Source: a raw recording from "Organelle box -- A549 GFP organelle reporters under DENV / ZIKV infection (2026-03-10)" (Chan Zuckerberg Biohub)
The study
Live A549 human lung adenocarcinoma cells, each well carrying one GFP-tagged organelle marker (NPM1, H2BC21, ACTB, SLC3A2 or G3BP1), were imaged in 3D every 6 h on a spinning-disk confocal, in two uninfected wells, a Dengue well and a Zika well.

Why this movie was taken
It is one of 16 NPM1 fields from the Zika-infected well D1, part of a systematic collection for comparing organelles and cell shape across conditions; it was not selected for any event. Left panel: GFP-tagged NPM1, a nucleolus marker, as a maximum projection that may not span the full cell depth (gamma 0.7; the brightest parts can saturate). Right panel: label-free phase of the same field, one plane, reconstructed from brightfield. Scale 0.353 µm per pixel. Only 4 frames, at 0, 6, 12 and 18 h after the first; filming began a few hours after virus was added, dose not given. No channel reports which cells are infected. Cells can move, divide or detach unseen between frames. Bleaching, drift and focus are uncorrected, and fields of one well may overlap.

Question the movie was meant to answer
In a Zika-exposed well, do the NPM1 signal and the cells' number, shape and phase texture change over 18 h, and if so how, relative to uninfected controls?

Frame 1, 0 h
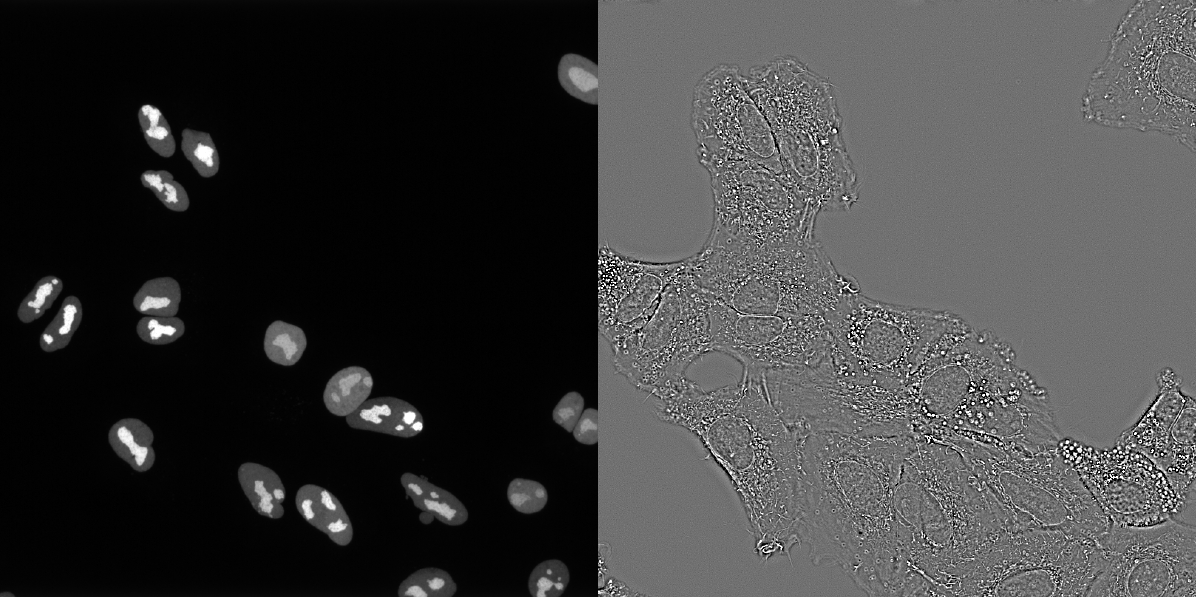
These A549 cells form a flat epithelial island, and GFP-NPM1 reports their ribosome factories. NPM1 builds the nucleolus's outer granular component, where ribosomal subunits mature, and exchanges with the nucleoplasm. In other work, blocking rRNA synthesis rounds nucleoli and releases NPM1. Zika replicates on ER membranes in the cytoplasm, but flavivirus capsid proteins can enter nucleoli, and Zika lowered nucleolar NPM1 in neural progenitors [PMC5709411], so the experiment asks whether infection disturbs nucleoli, vacuolates the cytoplasm or kills cells.

Hours after virus addition, most cells still look adherent and biosynthetically active. About twenty nuclei hold one to several irregular, lobed nucleoli against dim nucleoplasm, a form typical of ongoing ribosome production, though NPM1 does not measure it directly. Phase shows spread cells with distinct nuclei and no obvious rounded mitotic or dying cells; open substrate leaves room to migrate.

The cells already differ. A few nuclei, including two near the island's centre, show weaker nucleolar NPM1 and relatively brighter nucleoplasm. Both of those cells, and several such cells at the right edge, also carry coarse droplets or vacuoles. Early stress or infection could explain this, but uninfected wells of the same experiment contain similar weak-contrast nuclei, so variable tag expression and ordinary lipid stores are at least as likely. One elongated nucleus carries a small bud, possibly pre-existing nuclear instability, which uninfected cells also show. Nothing here identifies infected cells.

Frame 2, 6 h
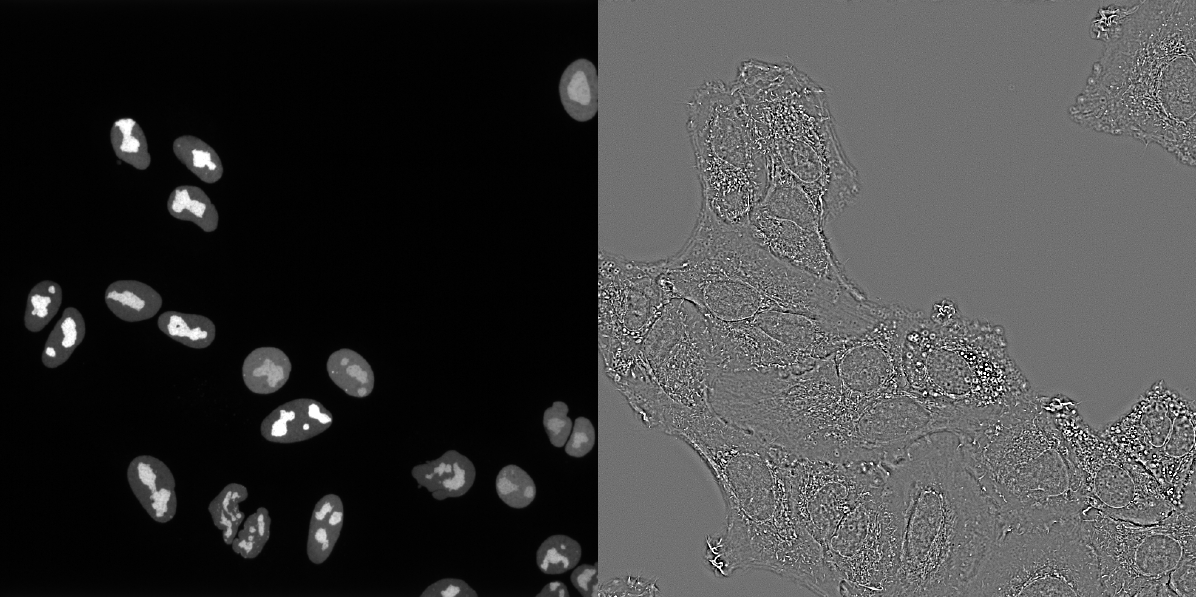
The island keeps remodelling as a living epithelium: cells migrate and spread, closing the small gap on its left side, while most nuclei keep large, lobed nucleoli. There is no field-wide NPM1 release or nucleolar rounding of the kind rRNA-synthesis block would produce.

One notched nucleus in the lower island has apparently been replaced by two small, adjacent, misshapen nuclei with finely divided nucleoli. Division between frames, with nucleoli still reassembling in G1, is the likeliest reading; their cytoplasm holds no NPM1 haze, so nuclear import has probably been restored. Similar misshapen pairs appear in uninfected wells, so this need not be viral; fragmentation of one abnormal nucleus is possible. The budded nucleus is now more jagged, suggesting persistent nuclear instability, which A549 cells can show without virus.

The two central nuclei with weak nucleolar contrast kept both that contrast and their lobed nucleoli, which favours a stable expression difference over progressive release, though a few tiny NPM1 spots now show near their edges. Their cytoplasm has diverged: around one, vacuoles or droplets have spread to more sides of the nucleus, while the other has lost most of its perinuclear droplets. Ordinary lipid turnover fits changes in both directions better than a uniform viral vacuolation would, although focus may contribute.

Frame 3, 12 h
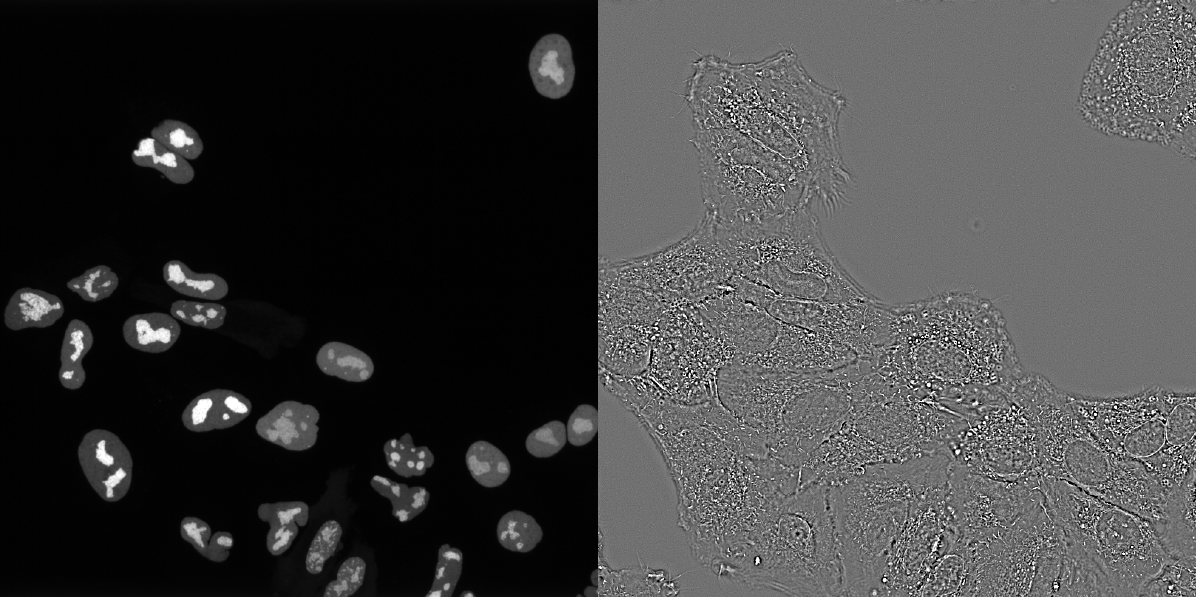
The population is proliferating despite virus exposure. In three places, single nuclei appear to have given way to pairs, or a nucleus has been added, with small, divided nucleoli: the left group, the lower island, and where the jagged nucleus lay. No mitosis was caught. A faint NPM1 haze fills the cytoplasm of four cells, apparently two sister pairs. Mitosis releases NPM1 into the cytoplasm, so incomplete reimport in early G1 is the likeliest cause; in uninfected wells, late-mitotic and newborn pairs show the same haze with finely divided nucleoli. Leakage from damaged nuclei is less likely.

The cells also keep migrating: three nuclei stood in the island's projecting tip, and two remain, the third having probably moved down into the left group.

The small, lobed pair beside the jagged nucleus's old position suggests that it divided with its instability intact. The earlier misshapen pair has probably separated, favouring division over fragmentation, though one presumed daughter now has a small satellite body.

Most other nuclei keep bright, lobed nucleoli. Of the two weak-contrast nuclei, one is stable; the other is now indented and larger, about 230 to 295 µm², with additional nucleolar bodies, compatible with growth before division or with early stress. The coarse vacuoles around the former are less prominent, which weakens progressive infection-driven vacuolation, although focus could contribute.

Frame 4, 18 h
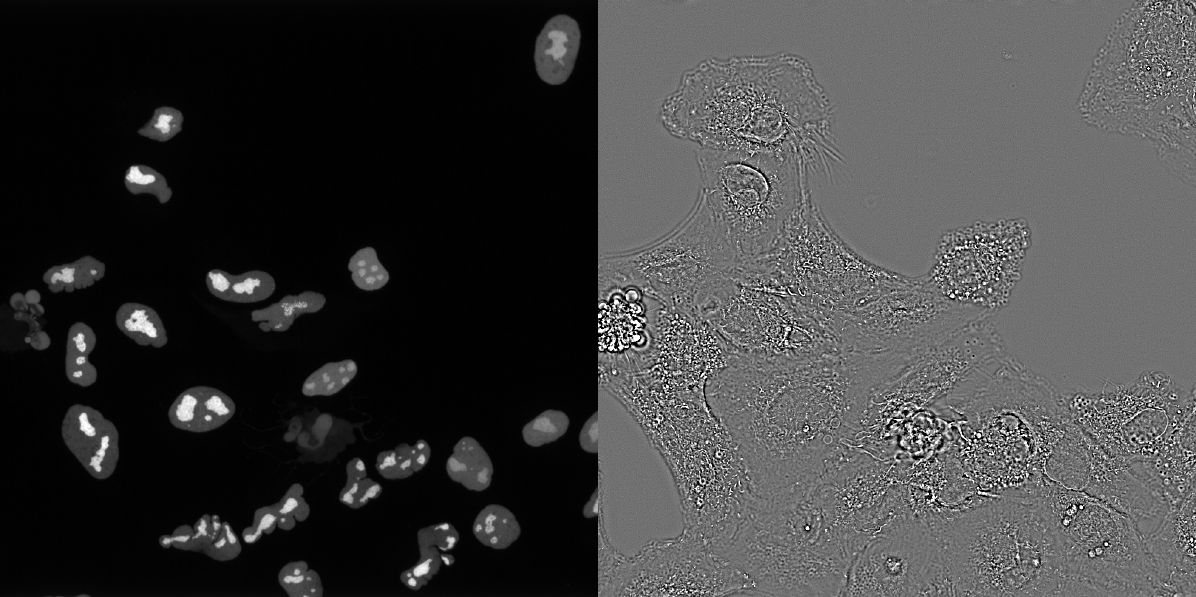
The system now combines continued growth with death: two cells appear to be dying, probably by apoptosis. At the left edge, a nucleus that held one large, ragged nucleolus has apparently given way to rounded fragments, and phase shows a blebbed cell. Near the centre, another shrunken, blebbed cell trails thin retraction fibres. NPM1 has lost its nucleolar pattern in both and lies dimly in both cytoplasms, suggesting nucleolar collapse and leaking nuclear envelopes.

The central corpse lies where the indented weak-contrast nucleus was. Two smaller weak-contrast nuclei (about 160–170 µm²) with several small nucleoli are nearby, so the other such cell probably divided; migration could confuse these identities.

Surviving nuclei have deformed widely: about half of those fully in view are now scalloped, knobbly or bent. The two tip nuclei shrank from roughly 180 to 125–140 µm²; one is pointed, and the other curves around a rounded granular body about 8 µm across. Perinuclear Zika factories, known from Vero cells [PMC5915449], could press on nuclei this way, but so could ordinary organelles or traction. Three uninfected fields show about one irregular nucleus in six at this time, making a link to the Zika well plausible but unproved.

One nucleus beside the bean-shaped nucleus has only fine NPM1 specks, and its cytoplasmic haze has faded to roughly half. Slow clearance after division fits, but haze elsewhere is gone within 6 h, as in uninfected wells, so delayed import or a leaky envelope remains possible. Many others keep large, lobed nucleoli, so nucleolar damage is cell-specific.

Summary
GFP-NPM1 marks the granular nucleolar layer where ribosomal subunits mature, so its pattern reports nucleolar organisation, not ribosome output directly. At 0 h about twenty nuclei in a spread A549 island mostly held large, lobed nucleoli, although several already showed weak nucleolar contrast. By 6 h the cells had closed the island's small gap. A pair of small nuclei with divided nucleoli had replaced one nucleus, probably through an unseen mitosis.

By 12 h there were roughly 25 nuclei, including more presumed daughters; two apparent sister pairs lay within a faint cytoplasmic NPM1 haze, as newborn pairs do in uninfected wells. At 18 h the visible total was similar, but two cells appeared to be dying, with blebbed bodies and lost nucleolar pattern. About half of the surviving nuclei were knobbly, scalloped or bent, most densely in the lower island but also in the left group and tip. Many neighbours kept ordinary lobed nucleoli, so nuclear shape changed more than nucleolar organisation.

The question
Partly: nuclear shape changed more here than in the uninfected fields examined, but the movie cannot attribute this to Zika. NPM1 remained nucleolar in most cells, with a steady, roughly fivefold nucleolus-to-nucleoplasm contrast; uninfected fields were similar, and they too contain weak-contrast nuclei and hazy newborn pairs. Irregular nuclei rose from about 1 in 15 to about 11 in 20 here. By the same outline measure, three fields of the Zika well rose from 6 of 43 to 28 of 57, and three fields from two uninfected wells from 2 of 36 to 10 of 55; these automatic counts include a few split, touching or dying nuclei. The Zika fields share one well, so a well effect is not excluded. Nuclear number rose from about 20 to 25, with migration contributing an unknown share; uninfected fields also gained nuclei, so proliferation was not visibly blocked. Phase shows changing granularity in individual cells, but no steady, field-wide vacuolation. Clear death appears only at 18 h, and an uninfected field also holds a fragmented nucleus then, so two deaths are not diagnostic. There is no infection marker and no true pre-infection frame.

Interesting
1. Nuclear deformation without general NPM1 release is the clearest difference from the uninfected fields. Some of it may be inherited: the jagged nucleus at 6 h gave way to two lobed nuclei at 12 h, with irregular nuclei nearby at 18 h. But the tip nuclei shrank and bent without evident division, suggesting force from the cytoplasm, perhaps perinuclear viral factories, which form in Zika-infected Vero cells from about 12 h [PMC5915449]. Confidence is moderate for the shape change and low for cause. Frequent imaging of H2B and lamin, followed by dsRNA and viral-antigen staining, would test it.

2. One nucleus beside the bean-shaped nucleus had divided nucleoli and cytoplasmic haze at 12 h, and a similar nucleus at 18 h kept fine specks and about half the haze. Other hazy pairs, here and in uninfected wells, clear within one 6 h interval. Reassembly may have stalled, or the envelope may leak; confidence is low to moderate because identity is uncertain. An NLS reporter, a pre-rRNA-processing assay and capsid staining could separate these.

3. A weak-contrast nucleus with several small nucleoli lies in a compact, granular cell projecting from the island's free edge at 18 h. It may descend from a central weak-contrast cell, suggesting an inherited expression state. Weak-contrast nuclei in compact, granular cells also occur in an uninfected well, which argues against a virus-specific state. Confidence in the lineage is low. Lineage tracking, total NPM1 and lipid staining would test this.

